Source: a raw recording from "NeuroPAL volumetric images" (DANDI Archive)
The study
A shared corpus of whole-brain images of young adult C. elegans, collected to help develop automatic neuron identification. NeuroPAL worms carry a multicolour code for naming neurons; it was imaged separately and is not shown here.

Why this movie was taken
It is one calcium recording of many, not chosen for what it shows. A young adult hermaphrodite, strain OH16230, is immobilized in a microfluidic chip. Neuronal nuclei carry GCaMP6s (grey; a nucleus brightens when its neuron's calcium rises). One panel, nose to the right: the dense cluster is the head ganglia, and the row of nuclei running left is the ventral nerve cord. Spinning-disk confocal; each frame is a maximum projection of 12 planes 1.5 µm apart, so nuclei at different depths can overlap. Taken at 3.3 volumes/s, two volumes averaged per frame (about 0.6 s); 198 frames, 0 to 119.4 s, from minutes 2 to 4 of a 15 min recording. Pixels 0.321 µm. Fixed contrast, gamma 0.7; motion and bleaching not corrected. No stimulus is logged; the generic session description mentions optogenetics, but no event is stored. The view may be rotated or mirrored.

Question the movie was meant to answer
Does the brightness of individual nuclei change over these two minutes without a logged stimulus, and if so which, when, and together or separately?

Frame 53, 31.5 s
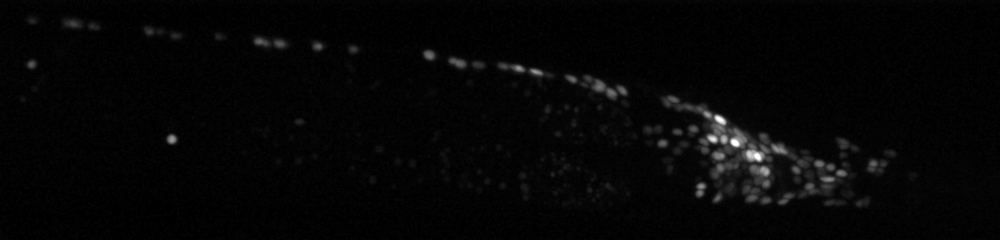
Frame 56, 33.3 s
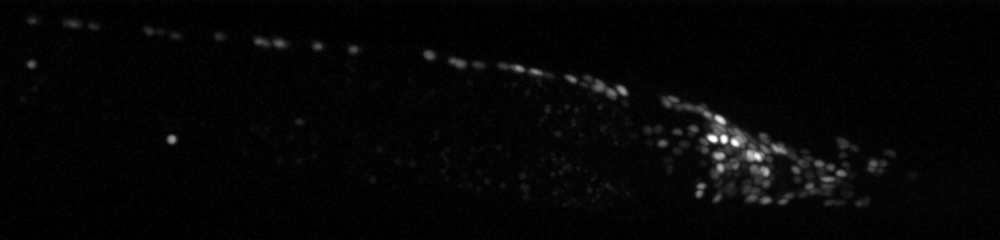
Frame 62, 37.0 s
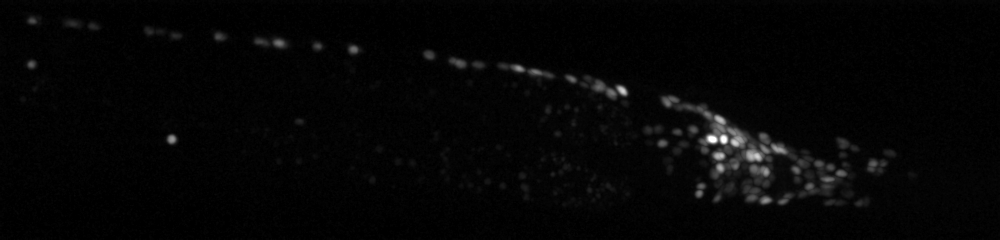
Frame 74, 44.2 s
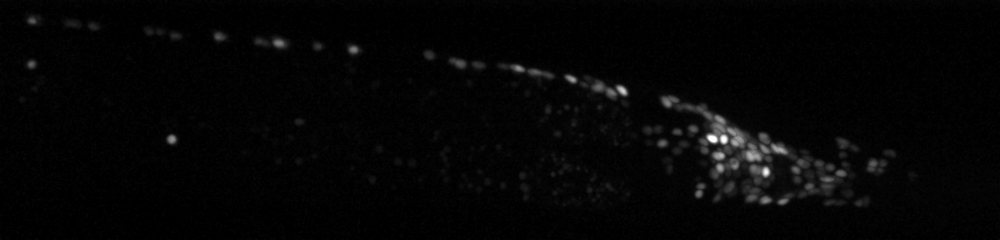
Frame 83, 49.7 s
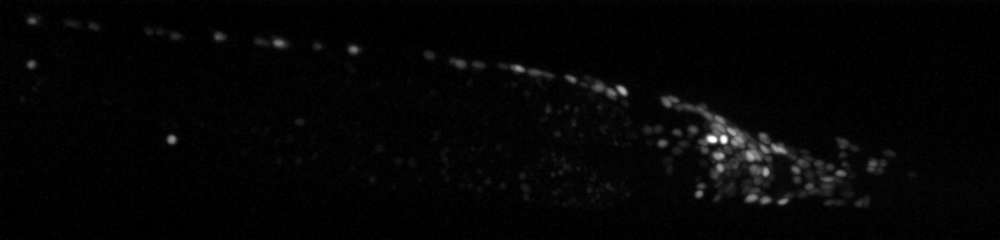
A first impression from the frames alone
A small deep neuron is active around transitions and attempted transitions but low during the long state. Seen: this cell brightens in the first seconds of the first episode (about 2-13 s). It is brighter again at 30.3 s, before the pair is clearly up, then fades by 33-37 s and stays dim through the long state. It returns by about 91 s and climbs during the partial event at 104-112 s. It therefore tracks starts of switches better than the sustained state. Inference: it may be a trigger or destabilising input rather than a member of the command pool. Its activity near 91-95 s without a switch shows it is not sufficient. Overlap with neighbours in the projection is a concern.

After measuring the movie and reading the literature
A neuron that lights up before brain switches
In a held-still worm, one small head neuron began to brighten two to three seconds before both of the brain's two spontaneous switches, but it also brightened twice with no full switch and stayed bright through the shorter of the two states, so it goes with switches without being shown to cause them.

What cannot be tested here comes first: two minutes of a projected movie hold two switches, and there is no cell name, no depth and no perturbation. Timing can be measured; triggering cannot.

An immobilized worm with no logged stimulus switches between two opposed activity patterns. A bright lateral pair turns on twice, for about 10 and 50 s, with other head and cord nuclei, while another pool fades. One small nucleus, at (766,183), begins to rise at 2.1 and 28.4 s; the pair follows at 4.8 and 30.7 s. It leads all seven pair-pool cells tested at both switches, at four thresholds, by 0.9-3.5 s. Between 40 and 80 s it is at its floor.

Three counts narrow the first reader's claim. Two of its four rises have no pair switch. It is low in only one of two pair-on episodes; through the short one it stays bright. And it is not alone or first: (717,198) leads by 2.8 s both times, and two other nuclei start earlier once.

The 'attempted transition' is partly real: at 105-110 s the pair nuclei change by +3.1% and -0.3% of range, but two other pool cells rise 17% and 23%.

Chance is unlikely, not excluded. Corrected over 74 cells, p is 0.038 by circular shift and 0.019 when random times come only from the non-pair state. In the one other worm, a nucleus also just behind the nucleus-poor gap is the strongest pre-switch riser at both switches (p=0.055 and 0.023). It differs by staying fairly bright in the state, is overlapped once by a neighbour, and is not the earliest nucleus at switch 2. The two cannot be called the same neuron.

Could the movie processing make this? Averaging two volumes blurs time by 0.6 s and plane order by about 0.3 s, less than the usual 2-3 s lead. The projection could merge nuclei: some neighbours correlate (up to 0.73 for non-dark ones), and one of five change maps is 2 px off. The excerpt limits the count and could hide switches with no lead.

Meaning (inference): the pair state is probably fictive reverse. Kaplan and colleagues (PMC7014571, opened) found head motor neurons such as SMDD and RMED peaking repeatedly in forward states of immobilized worms, slowed about tenfold, but tied SMD peaks to the end of reverse. A bursting head neuron of that kind fits best, weakly; a dedicated trigger or a shared input remain open. What is left as new is the lead and the partial recruitment. The record does not discuss either; the named paper could not be opened.

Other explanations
(1) A dedicated pre-switch interneuron that triggers or destabilises the state (first reader's inference). FOR: lead at 2/2 switches here, a similarly placed leader at 2/2 in worm 2, two pool cells recruited after the 103 s rise. AGAINST: 2 of 4 rises without a pair switch; high through the short episode; no causal test. 0.25.
(2) Shared unseen input, with cell 27 an early responder. FOR: co-active partners, r=0.77 and 0.87, one of which leads more. AGAINST: nothing measured here excludes or favours it. 0.22.
(3) Coincidence of an unrelated burster picked among many. FOR: two onsets per worm. AGAINST: max-over-cells p=0.019-0.038 and 0.023-0.055. 0.13.
(4) Overlap, drift or averaging artefact. FOR: a projection; some neighbours correlate. AGAINST: compact spot, smooth drift, 4 of 5 centroids within 1 px. 0.05.

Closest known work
Nearest, opened: PMC7014571 (Kaplan 2020). Same: immobilized whole-nervous-system imaging, forward/reverse command cycle, head motor neurons peaking several times within forward states and reduced in reverse. Differs: SMD peaks are tied to reverse termination; the passages I read report no lead at reverse onset. Left as new: the 2-3 s lead of one burster at both switches, and two pool cells rising without the pair.
PMC6624016 (opened): population activity predicts the next motor command up to 30 s ahead in immobilized recordings; a manifold model, no such cell in the passages read.
PMC13246447 (opened): neuron sequences in reversals and turns of moving worms; no matching lead in the passages read.
PMC8570696 (opened): reversal set AIB/AVA/RIM; no matching cell in the passages read.
PMC13661047 (opened): AVA, RME, SMDD, SMDV clusters; no onset lead in the passages read.
PMC12768384, PMC7862714 (not opened; abstracts): models of state switching.
Kato et al. 2015, cited by several of these, was not found in the search results and was not read; it may show such cells.

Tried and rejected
(701,186), bright at 31 and 119 s, as the intended cell: rejected, silent in the first episode. (744,139) as a second leader: rejected, leads 1 of 2 switches. The core pair partly rising at 104-112 s: not supported. Lead as a threshold or pair-saturation effect: rejected, holds at four thresholds and against pool cells well below the ceiling. Lead as a by-product of firing only in the non-pair state: state-restricted null gives p=0.019. Tests needed but not possible: 3D segmentation, the other 13 minutes, naming, perturbation.

